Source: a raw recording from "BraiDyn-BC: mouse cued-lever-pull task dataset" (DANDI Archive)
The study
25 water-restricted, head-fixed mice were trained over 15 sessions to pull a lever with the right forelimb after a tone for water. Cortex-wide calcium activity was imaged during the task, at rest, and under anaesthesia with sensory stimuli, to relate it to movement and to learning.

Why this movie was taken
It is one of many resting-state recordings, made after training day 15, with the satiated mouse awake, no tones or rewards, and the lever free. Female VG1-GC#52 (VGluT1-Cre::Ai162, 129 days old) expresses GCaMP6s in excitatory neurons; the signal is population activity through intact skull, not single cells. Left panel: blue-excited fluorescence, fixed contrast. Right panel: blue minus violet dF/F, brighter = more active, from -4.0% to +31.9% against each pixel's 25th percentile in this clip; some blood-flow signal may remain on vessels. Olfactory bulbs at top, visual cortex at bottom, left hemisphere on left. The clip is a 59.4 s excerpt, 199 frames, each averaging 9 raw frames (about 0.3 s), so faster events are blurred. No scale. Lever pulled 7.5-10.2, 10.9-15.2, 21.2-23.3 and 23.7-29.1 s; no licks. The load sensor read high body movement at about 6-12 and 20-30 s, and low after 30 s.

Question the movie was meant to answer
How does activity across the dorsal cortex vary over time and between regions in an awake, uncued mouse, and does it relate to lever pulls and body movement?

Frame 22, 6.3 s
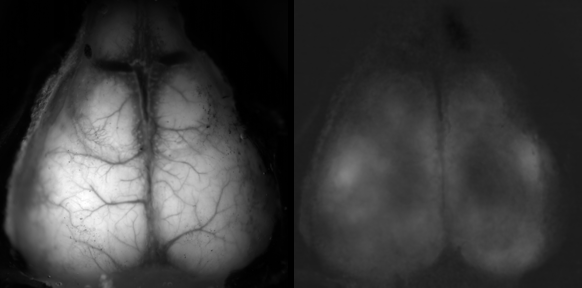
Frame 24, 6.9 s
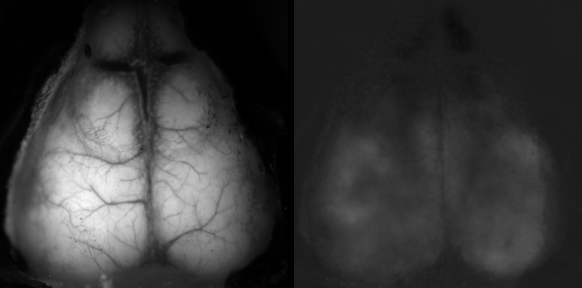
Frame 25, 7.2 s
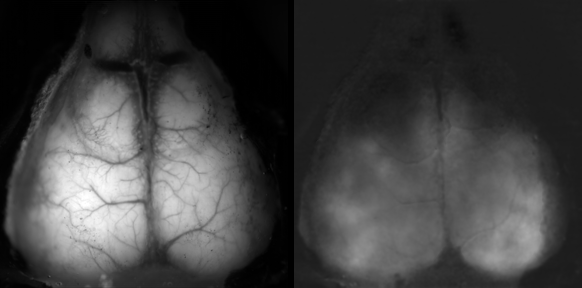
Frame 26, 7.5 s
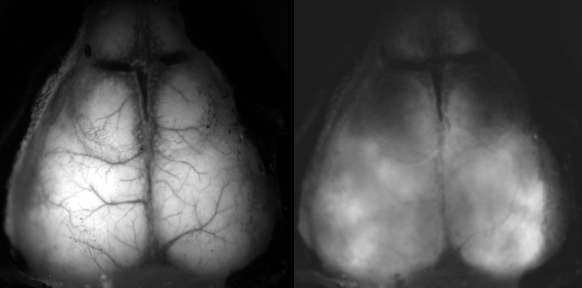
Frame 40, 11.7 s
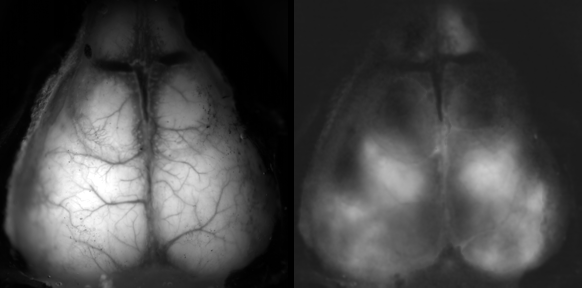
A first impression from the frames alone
A small, mainly one-sided lateral focus comes before most bilateral frontolateral events. Seen: an isolated right lateral focus stands out at 3.3-4.8 s, before the bilateral bands at 5.1-6.0 s. A right focus at nearly the same place appears at 33.0-33.9 s, before the event that builds from 34.8 s. A left focus in the mirror position appears at 42.0-42.3 s, before the burst at 43.2 s. A weak right focus appears at 54.3 s, just before the rise at 54.6 s. The notes treat these as unrelated local events. The event at 46.8 s is an exception, since left whisker cortex was low then, and some foci, such as those at 1.5 s, lead to no prompt event. Inference: one-sided sensory input or a local spontaneous burst may recruit the bilateral orofacial network through callosal and sensorimotor connections, or a small one-sided face movement may come before a larger bilateral one. With so few events, chance is possible.

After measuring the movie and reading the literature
One-sided face-cortex spots rarely foretell bilateral bursts
In a resting mouse, small spots in the cortex for whiskers or face do light up on one side only for one to two seconds, often before a two-sided frontal burst in this clip, but in four other awake clips (three other mice and one of this mouse doing a task) they came before such bursts no more often than expected by chance.

What could not be tested comes first: cause, face movement and order at the native 30 Hz. There was no face video, violet channel or intervention, and each frame averages about 0.3 s of a one-minute excerpt.

The spots are real. Three of the four cited foci stand clearly above their mirror site (3.6-4.4% dF/F local contrast against about 0.4-1.4%). All three show in the uncorrected blue image, 6-13 times frame noise, with negligible shift, so subtraction did not create them. The fourth, at 54.3 s, is one weak frame: 2.1 on the right against 0.9 near its mirror, with an equal left spot elsewhere. Frame averaging could have turned the start of a burst into that one.

In this movie the reader's order is visible. For the reader's own five events, 3-5 of 5 had a posterior lateral focus before them, with p from below 0.01 to 0.36 over 16 settings. But those events suggested the idea. Nine automatic onsets gave 4 of 9 against 3.7 by chance for the whole lateral zone, and 5-9 of 9 (p=0.02-0.14) for the posterior site.

The independent test came out against it. In the three other resting movies, 19 of 56 onsets had a posterior focus 0.3-1.5 s before, against 22.6 expected (p=0.95); a lower threshold gave 32 of 56 against 29.5 (p=0.22). The same mouse in the task gave 2 of 11. All five awake movies, from four mice, gave 23 of 76 against 23.8, and a threshold-free average was flat. Planting foci before 60% of onsets was always detected; before 30% it was missed at one of three thresholds. A minority effect is therefore open. Rec_16130970 was suggestive at several settings, and one lenient pooled test kept p=0.038 with the last frame removed.

Anatomy is mixed. In two of four cases the focus is about 35 pixels behind the burst's lateral site, and one fades as the burst begins; in the other two it shares the site. Side agreed 6 of 7 times here, 5 of 10 in rec_16131069.

The likeliest account, inferred, is frequent lateralised face-related activity on a mostly bilateral background. The nearest opened paper, PMC6510533, already describes largely bilateral ongoing activity with a unilateral part, weaker coupling away from the midline. Only the order would be new, and it did not replicate beyond the movie that suggested it.

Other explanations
(a) A focus recruits the bilateral network through callosal or sensorimotor paths: predicts excess before onsets (not found in independent movies) and spread from the focus. In 2 of 4 cases the focus is 35 px behind the burst's site; in one it fades as the burst starts; in 2 of 4 it shares the site. Causality untested. About 0.04.
(b) One-sided face movement before a bilateral one, in a minority of bursts or some mice: not excluded; no face video available. About 0.12.
(c) Vascular, brightness, edge or averaging artefact producing the foci: 3 of 3 clear foci are in raw blue and shift is tiny, but violet was not supplied so a vascular share is not excluded. About 0.04.
(d) Asymmetric first frame of the same burst: plausible for 54.3 s, since each frame averages 0.3 s. It does not explain everything: with frame -1 removed one lenient low-threshold test stays at p=0.038 (27 of 88), others are p=0.22-0.76.
(e) Side matching: focus and burst side agree 6/7 in main, 2/2, 5/10, 4/7 and 2/4 elsewhere. Left is stronger in three of five measured main-movie bursts and the right in one by more than a little, so 6/7 is weak support for the reader, not a demonstration.

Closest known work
Nearest: PMC6510533 (opened in passages): ongoing activity is largely bilateral with a smaller unilateral part, less bilateral away from the midline. Same: a one-sided component in ongoing activity. Differs: no test, in the passages read, of one-sided foci before frontolateral bursts. What is left as new is only that order, which did not replicate here.
PMC9671502 (opened in passages): cortex-wide activity predicts self-initiated lever pulls, limb somatosensory cortex most informative; decoders were bilateral.
PMC5174115 (opened in passages): review; callosum coordinates activity between hemispheres; bears on mechanism only.
PMC12307678 (source, opened): lateralised whisker-pad responses under anaesthesia.
PMC6891063 (whisking asymmetry and motor preparation; title from the source's references) and PMC6608481 could not be opened; leads only.

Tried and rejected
Tests the claim needs and could not be run: violet channel, native 30 Hz timing, face or whisker video, whole sessions, and any intervention for cause. Locating barrel cortex from the same mouse's anaesthetised movie failed: stimuli coincided with cortex-wide waves and left a residue near (72,252); area names are inferred from position. A check returned nothing and was rerun as a check. Also run: quiet-preceded onsets (p=0.32-0.78), without rec_16130970 (p=0.57-0.87), planted-effect control, posterior site only and the reader's own events. CORRECTION to my first draft: it said that pooled significance at the lowest threshold vanished with frame -1 removed. It does at onset 3.0 (p=0.32) and at onset 2.0 with the longer window (p=0.22), but not at onset 2.0 with the short window (p=0.038). It also called 54.3 s simply not one-sided; that was too strong. Many settings were tried and no multiple-test correction was made.

